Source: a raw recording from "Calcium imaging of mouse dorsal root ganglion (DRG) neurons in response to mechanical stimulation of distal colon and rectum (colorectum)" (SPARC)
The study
The authors keep DRGs connected to the colorectum ex vivo (bath 32–34°C), stimulate the colorectum mechanically (distension, mucosal shear) and then chemically, and record which sensory neurons respond and where they lie.

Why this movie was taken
It is one of many recordings in a survey of colorectal afferents across spinal levels, not chosen for its content. It shows the L6 DRG of a female mouse (29.7 weeks, saline group). VGLUT2 sensory neurons express GCaMP6f (brighter when calcium rises); widefield. The stimulus, inferred from the file name, is probably graded colorectal distension (15 to 60 mmHg); onset times are not recorded. Only a small share of a ganglion's neurons serve the colon. Top: fluorescence, reduced in size. Bottom: same field, aligned, each spot's rise over baseline relative to its surroundings (black none, white 4%), lightly smoothed; it hides field-wide changes, and movement, focus shifts or debris can light it up. Rings or crescents there during shifts are probably dust. 175 frames, about 0–35 s (timing from this mouse's other recordings), one in 12 of 2100 kept, so brief events can be missed. Scale not recorded.

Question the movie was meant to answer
Do any neurons in this ganglion change calcium during the recording, and if so which, when and how?

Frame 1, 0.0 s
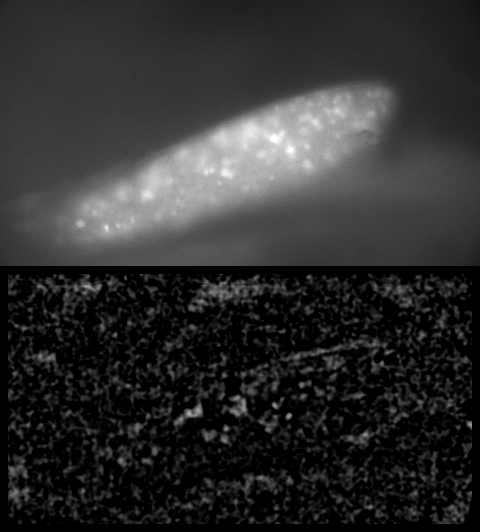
This L6 ganglion houses the cell bodies of pseudounipolar sensory neurons, each with one axon branch running to the periphery and the other toward the spinal cord. In mice, L6 is a main source of pelvic nerve afferents to the distal colon and rectum, but most of its neurons serve other targets such as skin, muscle and bladder. When the gut wall is stretched, mechanically gated channels in colorectal endings should depolarise them. Spikes then travel up the axon, and those that invade the soma open voltage-gated calcium channels, so GCaMP6f brightens. The experiment probably asks which somata are recruited as distension pressure rises, and whether they fire briefly or keep firing.

At the start the ganglion looks largely at rest. Dozens of VGLUT2 neurons glow as round somata throughout the tapered ganglion, some much brighter than others; in a single frame this could reflect indicator level, depth or resting calcium, so brightness alone does not mark an active cell. The difference map holds only weak patches, a few of them in mid-ganglion where somata lie. Their irregular shapes, and a thin line along the ganglion's border, suggest slight movement or focus change more than firing. No neuron can yet be called a responder.

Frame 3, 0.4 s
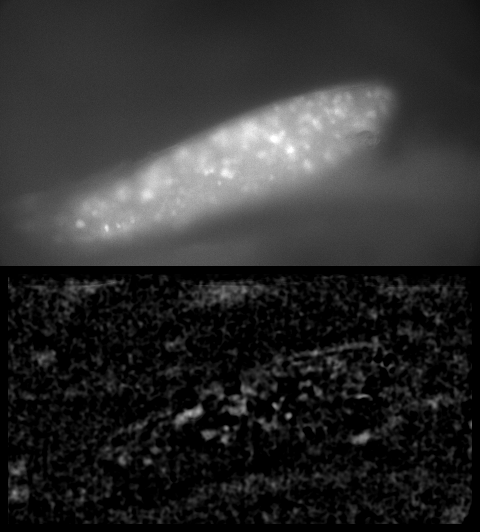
The ganglion's neurons stay quiet over this interval: no soma shows a clear new calcium rise. GCaMP6f can begin to brighten within tens of milliseconds of a spike burst, so 0.4 s is long enough for a strong volley from the gut to begin to show, though a lone spike could go undetected.

The weak mid-ganglion patches were already there at the start and keep their positions without a clear rise and decay. One small round spot coincides with a bright soma toward the broader end, so it could be a neuron with slightly raised calcium. However, its steadiness fits a small focus or baseline offset just as well, and the persisting line along the ganglion border favours that. The thin crescent now clearer beside the surface fold or debris is probably slight movement, and the patch beyond the ganglion's lower edge cannot be assigned to a soma. Either distension has not begun or it has not yet recruited any visible neurons.

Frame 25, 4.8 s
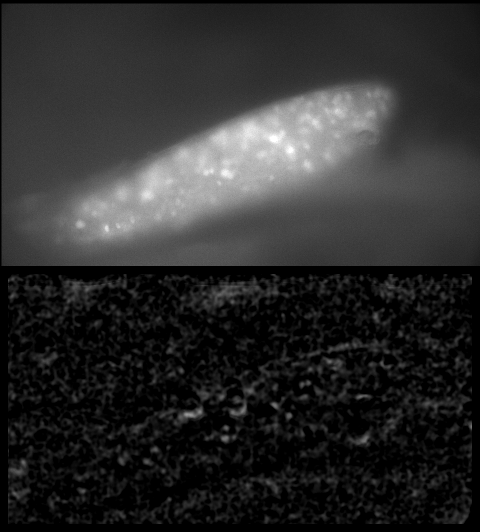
Colorectal distension has probably just begun, but no neuron in the ganglion yet shows an evoked calcium rise. The mid-ganglion patches and the round spot on the bright soma hold almost steady until about 4 s, then dim together by 4.8 s along with the line at the ganglion's border. Separate neurons finishing a burst would each decay on their own course, and the border is not a soma, so a shared fade points to the tissue shifting slightly. The remaining mid-ganglion patches look more like crescents, which also fits a shift rather than firing.

The ganglion jumps at 4.6 to 4.8 s after lying still. It is attached to the gut by its nerve, so filling the colorectum could tug it. Random drift is less likely, because two other recordings of this ganglion show a jump at the same moment, as a timed pressure step would produce. Pressure itself is not recorded, so this onset is inferred. Mechanically gated endings need time to drive spikes to the soma, and only about 0.2 s has passed, so the neurons' silence says little about their thresholds.

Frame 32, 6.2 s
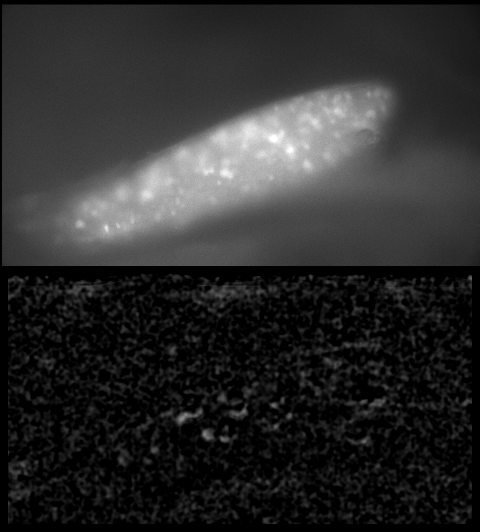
One mid-ganglion neuron is probably raising its calcium, the first likely responder here. A compact spot appears between 5.2 and 5.6 s over or beside a small pair of bright somata, becomes rounder and persists to 6.2 s, a rise of about 2% while most of the ganglion stays quiet. Spikes have probably invaded that soma and opened voltage-gated calcium channels. The rise starts within about a second of the ganglion's jump at 4.6 to 4.8 s, the delay expected if a distension step stretched the ending.

Movement is the rival explanation, because the ganglion is still creeping and the crescents around the surface fold or debris change too. Two things weaken it: the spot is round where the dust patches are arcs, and two other recordings of this ganglion, in slightly different focus, show a strong calcium rise at the matching place after the same jump. The soma looks soft-edged here, so it probably lies outside the focal plane. This makes it a probable colorectal afferent recruited by the first, weakest step.

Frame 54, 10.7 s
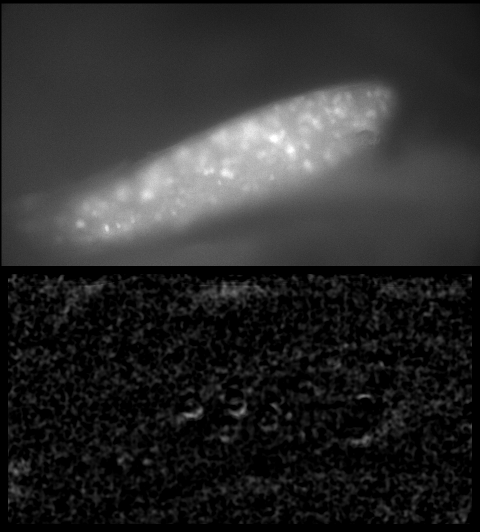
Two mid-ganglion neurons have probably fired in turn during what looks like the first distension step. The one that brightened first loses its calcium signal by about 7.0 s. As it fades, a second soft-edged spot nearby, at the end of one of the arcs, brightens from about 6.2 s, peaks near 6.8 to 7.0 s at one to two percent above its start, and weakens by about 9 s. Both fall while the ganglion is still displaced, so these afferents probably adapt: spiking slows although the stretch is held, and pumps and buffers then clear the calcium.

An arc, probably a dust shadow, underlies the second spot, so its size is uncertain here. Two other recordings of this ganglion show a neuron at the matching place that brightens after the same jump, which makes calcium the better explanation.

The ganglion slides partway back at about 9.5 to 9.9 s, roughly five seconds after its jump. This laboratory has used 5 s distension steps (PMC6513768), so the first step has probably ended. The arcs strengthen again as the tissue moves, consistent with dust.

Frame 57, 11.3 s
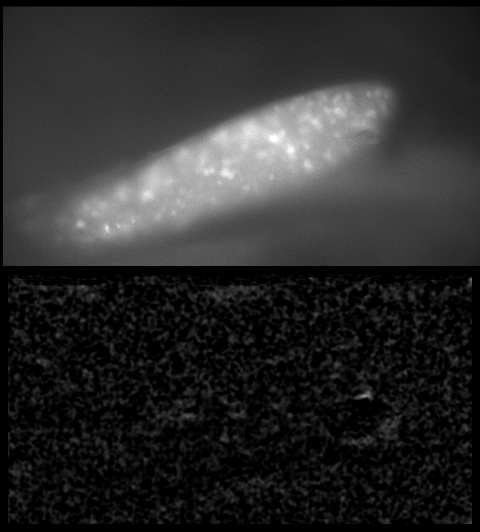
The ganglion has been pulled again, probably by a second distension step, and its neurons show no convincing evoked calcium rise yet. The mid-ganglion arcs hold until 10.9 s, weaken by 11.1 s and nearly vanish by 11.3 s, as the ganglion shifts further than it did the first time. Unrelated somata would not be expected to clear calcium in step with such a shift, so this strengthens the reading of the arcs as dust shadows exposed by movement.

Weak spots over a few bright somata, two toward the narrow end and one in mid-ganglion, also fade into the background. Calcium clearance after a small burst could do this, but bright cells are also the most sensitive to movement and focus, and these spots barely exceed the flicker. The crescent at the surface fold or debris persists, as expected of an edge rather than a soma.

The pull comes about 6.5 s after the first, and two other recordings of this ganglion show it at nearly the same time, which favours a timed stimulus over drift, bath flow or spontaneous gut movement. Afferents have had only a fraction of a second to respond.

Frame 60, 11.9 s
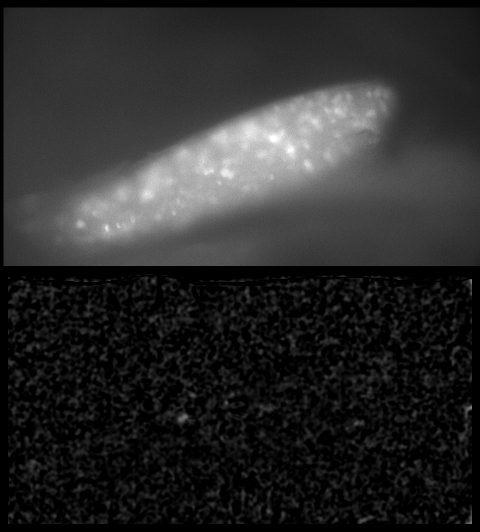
A mid-ganglion neuron is probably raising its calcium in response to the second distension step. A soft-edged spot grows from a weak patch between 11.3 and 11.7 s and holds to 11.9 s, over diffuse somata that probably lie below the focal plane. It sits where a neuron brightened near 7 s, after the first pull, so the same cell has probably fired again. A rise within about half a second of the pull suits a stretch-sensitive colorectal ending whose spikes invade the soma and open voltage-gated calcium channels.

Dust remains a partial explanation: the spot borders a dark disc, a faint ring forms nearby, and the crescent at the surface fold or debris fades by 11.7 s as the ganglion settles. However, the neighbouring arcs have nearly gone while this spot grows, and in two other recordings of this ganglion the matching soma brightens after the same two pulls. Recruitment is sparse, as expected when only a small share of the ganglion serves the colon.

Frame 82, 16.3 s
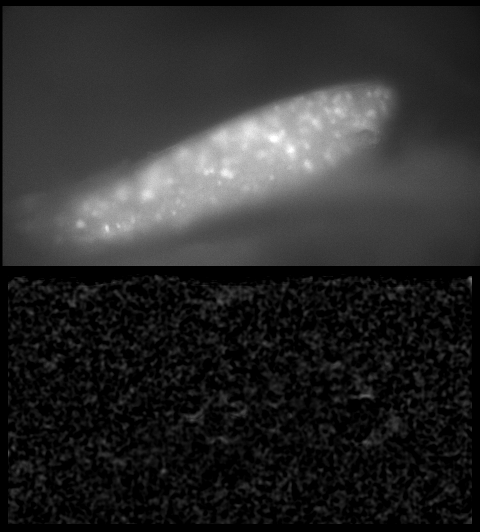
The mid-ganglion neuron returns toward baseline although the ganglion is still held in its pulled position. Its spot is compact at 12.7 s, weaker at 13.3 s and lost by 14.1 s, an event of roughly two seconds. A burst that slows under maintained stretch would do this, with pumps and buffers clearing calcium as spiking falls; this is adaptation, as after the first step. The ganglion's position barely changes between 11.9 and 14.1 s, so movement explains the fade poorly. In two other recordings of this ganglion the matching soma also fades before the second step ends.

The rise is under one percent here, probably because the soma lies out of focus, and faint rings come and go nearby, so its size and exact time course are insecure.

At 16.1 to 16.3 s the ganglion slides back, about five seconds after it was pulled, so the second step has probably ended. Arcs return close to where the spot had been and the crescent at the surface fold or debris reappears, both expected of shifted dust or edges. No other soma shows a secure response to this step.

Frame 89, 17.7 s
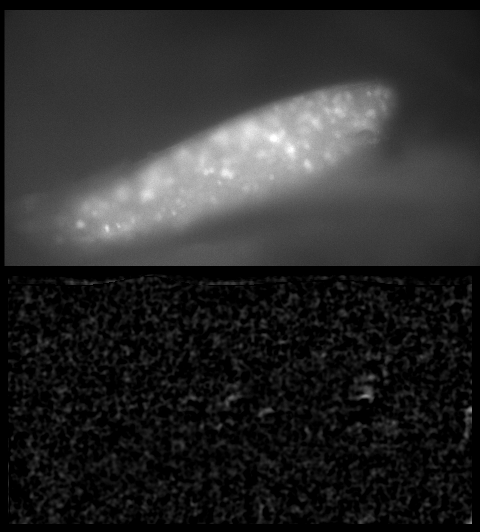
No neuron shows a convincing calcium rise over this interval; the ganglion is being pulled again, probably by a third distension step. The mid-ganglion arcs persist to 17.3 s, almost vanish at 17.5 s, and by 17.7 s are replaced by arcs in different places that curve the opposite way, just as the ganglion shifts further than before. Calcium fills a soma that stays in place and should not jump between neighbouring positions in 0.2 to 0.4 s, so dust shadows crossing their baseline position explain this better. The brightest change, at the surface fold or debris, fades by about 16.9 s, returns at 17.5 s and strengthens with the same shift, so it is not a responding cell either.

This is the third pull, again about 6.5 s after the last and larger, and two other recordings of this ganglion show it within about 0.2 s of the same time. A rising staircase of that kind fits graded colorectal pressure pulling on the nerve better than gut contraction or drift. Recruitment by this step cannot be judged yet, because the pull has only just come.

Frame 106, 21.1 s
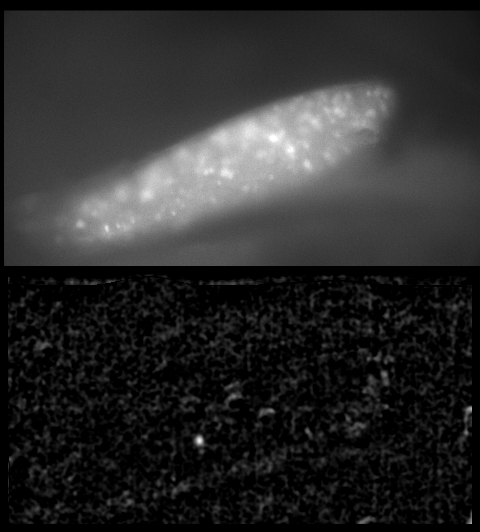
A mid-ganglion neuron is firing and loading its soma with calcium, probably in response to the third distension step. Its signal emerges at about 18.9 to 19.3 s, some 1.5 s after the ganglion was pulled, is a compact spot by 19.9 s and is still strengthening at 21.1 s, about 4% above baseline. A climb over about two seconds suits repeated spikes, each admitting calcium through voltage-gated channels faster than pumps and buffers clear it; a single spike would peak sooner and fade.

The spot stays round while the ganglion's position and the neighbouring arcs hold steady, so movement or dust explains it poorly. This soma showed no secure rise during the first two pulls, so its threshold is probably higher. If the steps follow the expected series, it lies between the second and third pressures, as in the laboratory's high-threshold muscular afferents, putative nociceptors (PMC6513768).

Just before it, at about 18.1 to 18.9 s, a faint patch about a soma's width away brightens briefly where a neuron had lit near 6 s. That cell has probably fired again, weakly. Recruitment remains sparse.

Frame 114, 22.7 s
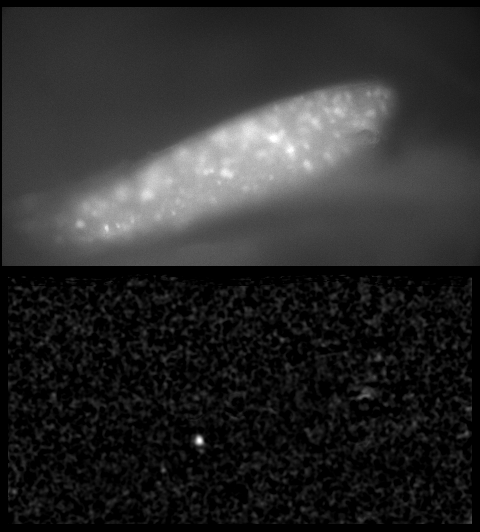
The mid-ganglion neuron is holding raised calcium, and this now looks like a real response. Its soma strengthens to about 22 s, roughly 5% above baseline, and then stays near that level through 22.7 s, almost four seconds after the rise began. Continued spiking would explain this: calcium entry through voltage-gated channels roughly keeps pace with pumps and buffers, as in an ending that adapts little while the gut wall is held stretched.

The tissue's movement gives a good test. At 22.5 to 22.7 s the ganglion slides back, about five seconds after the third pull, so the distension step has probably just ended. The neighbouring arcs fade and the signal at the surface fold or debris changes too, yet this soma stays round, in place and equally bright. Dust shadows should have changed with the shift, so that explanation is now very weak. Calcium should outlast the stimulus for a time, because the soma has to clear what it took up.

No other soma securely joins it. A slowly adapting, high-threshold colorectal afferent fits this timing, although pressure itself is not recorded.

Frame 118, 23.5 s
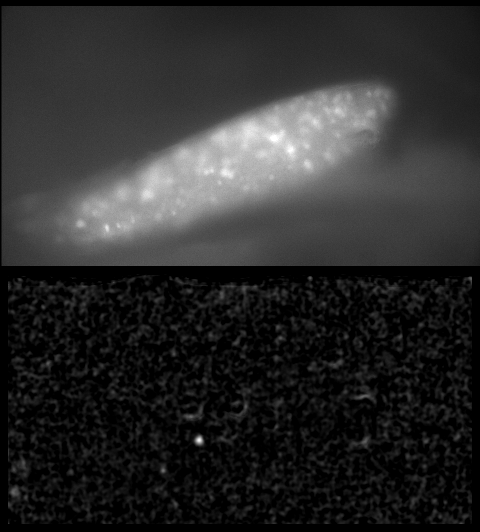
The mid-ganglion neuron keeps its calcium raised, now almost a second after the third distension step probably ended. Its soma stays round and in place, near 5% above baseline to about 23.3 s and perhaps slightly weaker at 23.5 s. Either the ending keeps firing briefly after the stretch is released, or the loaded soma has not yet visibly cleared its calcium; one frame in 12 cannot separate the two. The soma also acts as its own control: after the ganglion slides back, the arcs return at 22.9 s and a crescent re-forms at the surface fold or debris by 23.3 s, yet this signal barely changes.

A second neuron may be joining. A faint, compact spot toward the narrow end, near small somata, keeps its position from 22.7 s and becomes a little clearer by 23.3 to 23.5 s. It is only one to two percent and barely above flicker here. Another recording of this ganglion shows a soma brightening at the matching place during the later distension steps, so weak firing is plausible, but it stays a candidate. Recruitment remains sparse.

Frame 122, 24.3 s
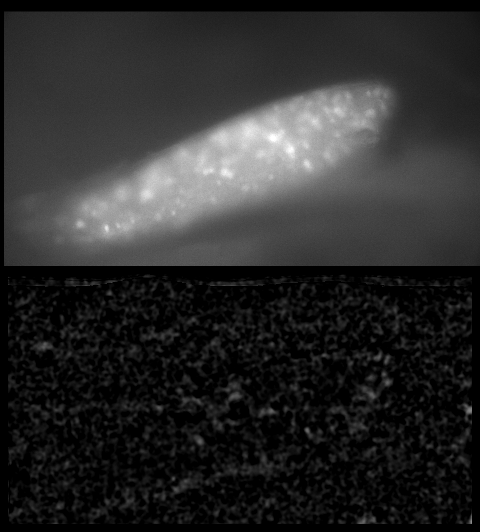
The mid-ganglion neuron has probably stopped firing, or slowed sharply, and is clearing its calcium. Its soma dims stepwise from 23.5 to 24.1 s without moving, leaving a faint trace at 24.3 s, about five seconds after the rise began. The fade starts about a second after the ganglion slid back at 22.5 to 22.7 s, so the end of the third distension step probably silenced the ending. Once spikes no longer open voltage-gated channels, pumps and buffers remove calcium faster than it enters, and GCaMP6f dims. The neighbouring arcs still hold at 23.9 s while the soma is already dimming, so the fade is not simply their shift.

At 24.1 to 24.3 s the ganglion is pulled again, to its most displaced position so far. This is probably the fourth distension step, since two other recordings of this ganglion show it within about 0.2 s of the same time. Movement may have deepened the last part of the fade, and new patches over several bright areas appear with the pull, so they are probably displacement rather than recruitment.

The weak candidate toward the narrow end is lost by about 23.9 s; brief weak firing and flicker both remain possible.

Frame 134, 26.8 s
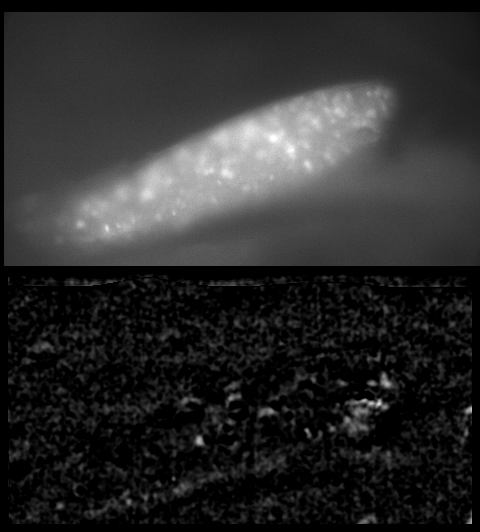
The mid-ganglion neuron fires again, probably driven by the fourth distension step. Its soma is still a faint trace at 24.7 s, about half a second after the ganglion was pulled, brightens by 25.1 s, peaks near 25.5 s at about 3.5% above baseline, then stays raised and slightly weaker to 26.8 s. This climb starts sooner after the pull and is faster than the previous one, as expected if a stronger stretch drives a brisker opening burst. The peak is nevertheless lower, so the ending may be partly desensitised, or the displaced soma may be less well focused. The slight decline would fit adaptation, with pumps and buffers starting to win.

The arcs are back at 24.7 s, before the soma brightens, and hold nearly steady while it peaks, so movement does not explain the rise.

A second soma, toward the broader end, may also be brightening from about 25 s, by roughly 2%. It lies among displaced bright edges, so this is only a candidate. The broad, jagged brightening at the surface fold or debris by 26.8 s has dark edges and is probably displacement.

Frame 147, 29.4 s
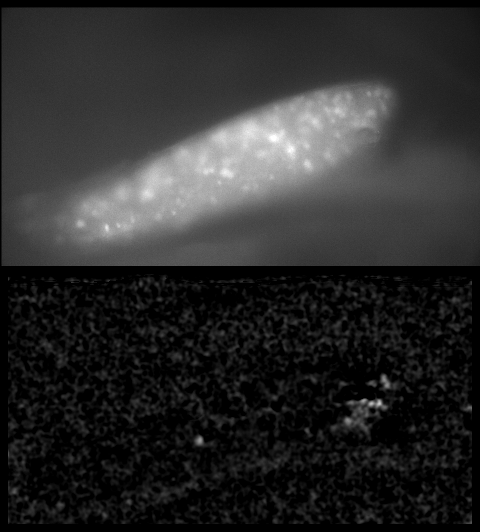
The mid-ganglion neuron keeps its calcium raised for as long as the fourth distension step probably lasts. Its soma stays compact and in place from 26.8 to 29.4 s, sagging only slowly from about 3.5% near its peak to 2 to 3% above baseline. Continued spiking at a gently falling rate explains this, with calcium entry nearly matching removal by pumps and buffers. Responding throughout two successive steps is what a slowly adapting stretch-sensitive afferent would do.

At 29.2 to 29.4 s the ganglion slides back, about five seconds after the pull, as at the end of each earlier step and at the same time in two other recordings of this ganglion. The mid-ganglion arcs vanish together, yet this soma is still visible at 29.4 s. Losing the arcs therefore need not dim the cell, which supports the dip near 24.3 s as a real pause between steps.

The candidate toward the broader end stays about 2% above its earlier level, but it is irregular and surrounded by displaced edges. The surface fold or debris dims by 27.6 s and brightens again with the shift at 29.4 s, as a displaced edge would.

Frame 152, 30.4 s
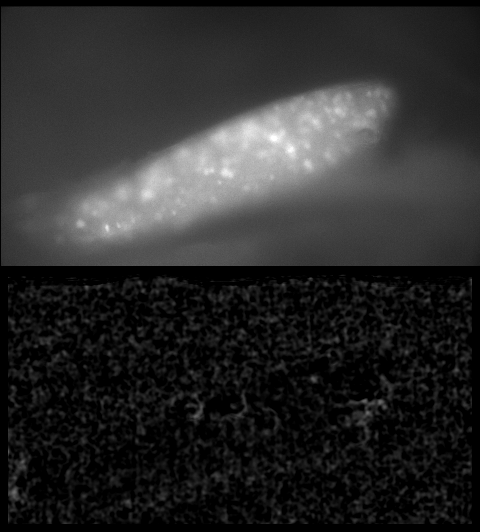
The mid-ganglion neuron has probably stopped firing as the fourth distension step ended, and its soma is clearing the calcium from its second episode. The ganglion slid back at 29.2 to 29.4 s; the signal is still compact at 29.4 s, fades stepwise in place to a trace at 30.0 s, and is nearly lost in the background by 30.2 s. With spikes no longer opening voltage-gated channels, removal by pumps and buffers would outpace entry. The arcs return from 29.6 s as the soma dims, so a focus change may have speeded the fade. But this cell stayed bright earlier with the arcs both present and absent, so their return alone does not explain its loss.

Two episodes of about five seconds, each starting soon after a pull and ending within one to two seconds of release, are better explained by graded distension than by spontaneous bursting.

The surface fold or debris brightens and then weakens by 30.4 s, as a moving edge would. The candidate soma toward the broader end dims during that disturbance and is a faint, compact spot again at 30.4 s. It may have been raised before the release, so this need not be a new onset.

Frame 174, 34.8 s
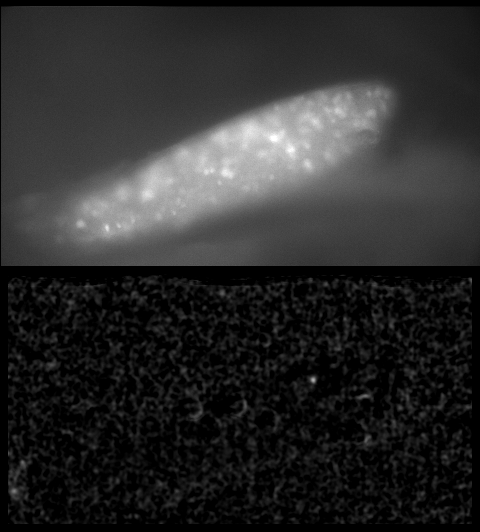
A second neuron, toward the broader end of the ganglion, keeps its calcium raised for over five seconds after the fourth distension step probably ended. The signal lies among bright somata, is faint to 31.2 s, climbs by 31.8 to 32.6 s, sags slightly by 34.0 s and strengthens again by 34.8 s, reaching about 3% above baseline. Calcium kept up this long suits repeated spiking, with entry through voltage-gated channels at least matching removal. The sag and recovery could reflect a varying spike rate or flicker.

Movement explains it poorly now: the ganglion has lain nearly still since about 30 s, and the same soma was dark at 23 s, when the ganglion sat in almost the same position. The surface fold or debris nearby fades, brightens at 33.4 s and fades again, while this spot stays round and in place. A slow local focus change on a bright soma is not excluded.

The mid-ganglion neuron shows no third episode, as expected with the stretch released. The second neuron could be an afferent left discharging after the strongest step, or one firing spontaneously. Unlike the first, it is not locked to the pulls.

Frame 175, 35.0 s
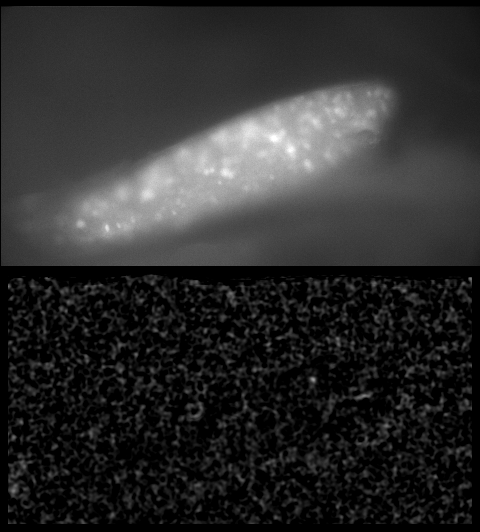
The second neuron, toward the broader end, still holds raised calcium as the recording ends, so its firing has probably continued to the last frame. Its soma is slightly dimmer at 35.0 s, but a 0.2 s change no larger than its earlier flicker cannot show that spiking has stopped. The paired mid-ganglion arcs break up and a small hollow ring takes the place of one, while this soma stays round and in place. The ring is probably a dust shadow, not a further responder.

Over the whole recording, the ganglion was pulled four times in rising steps of about five seconds, probably by graded distension. One mid-ganglion neuron fired through the third and fourth pulls, as a high-threshold colorectal afferent would. Two fainter neurons beside it probably fired briefly after the earlier pulls, and one of them weakly again after the third. The second neuron probably began during the fourth pull and outlasted it. Such sparse recruitment suits the few colonic afferents among neurons serving other targets. A pressure record and repeats would be needed to fix thresholds.

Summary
Sensory neurons in the L6 ganglion relay signals from peripheral targets, including the colorectum, to the spinal cord. When spikes invade a soma, voltage-gated channels admit calcium and GCaMP6f brightens; as firing falls, pumps and buffers restore baseline. The ganglion was pulled four times, at about 4.7, 11.2, 17.6 and 24.2 s, further each time, and slid back about five seconds later. Two other recordings of this ganglion show the same staircase within about 0.2 s, and this laboratory has used four 5 s distension steps (PMC6513768), so the pulls probably mark graded distension.

Two faint, out-of-focus mid-ganglion neurons probably fired briefly after the first pull, one near 5.4–6.4 s, the other near 7 s. The latter fired again near 12–13 s, the former weakly near 18.5 s. A third mid-ganglion neuron gave the clearest response: its calcium climbed from about 19 s to roughly 5% above baseline, fell from 23.5 s, rose again from 24.7 s to about 3.5%, and was nearly lost by 30.2 s. A fourth, toward the broader end, probably rose from about 25 s, became clear after 31 s and was still raised at 35.0 s. The spiking itself is inferred.

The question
Largely answered. One mid-ganglion neuron changed its calcium in two episodes of about five seconds, during the third and fourth pulls: absent at 10.7 s, compact at 21.1 s, still raised at 26.8 s, absent at 35.0 s. It showed no secure rise during the first two pulls. Two fainter neurons beside it probably responded for one to two seconds after earlier pulls; each is weak here, but its matching place lights up after pulls in two other recordings of this ganglion. A neuron toward the broader end was raised to the end (31.8–35.0 s); its start, near 25 s, is uncertain because displaced edges surround it.

Distension is the likely drive for the first three, since their rises follow the pulls. Pressure was not recorded, so thresholds in mmHg are inferred. Brief responses, or a rise shared across the ganglion, could have been missed.

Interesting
1. The clearest neuron ignored the first two pulls and fired through the last two. If the steps were 15, 30, 45 and 60 mmHg, its threshold lies between 30 and 45 mmHg, as in high-threshold muscular afferents, putative nociceptors (PMC6513768). Moderate confidence: timing is secure, pressure is not, and neither other recording shows a clear response at its place. Test: a synchronised pressure record, repeats in the same focal plane, and a passive nerve tug to exclude stretch of the axon.

2. Its second response began sooner after the pull and rose faster, yet peaked lower. A stronger stretch could drive a brisker burst from a partly desensitised ending, or displacement could have defocused the soma. Low confidence. Test: all 2100 frames, focal stacks, and longer rests between steps.

3. One faint neuron fired after the first two pulls and not the last two, also in the other recordings. It may adapt or fatigue as steps accumulate, or be displaced out of view. Moderate confidence in the pattern, low in the cause. Test: steps in random order.

4. The neuron toward the broader end stayed raised for over five seconds after the last release. It could be an afterdischarge following the strongest step, or spontaneous firing. Low confidence from one occurrence. Test: repeated steps, unstimulated controls, and spike-conduction block in the nerve.

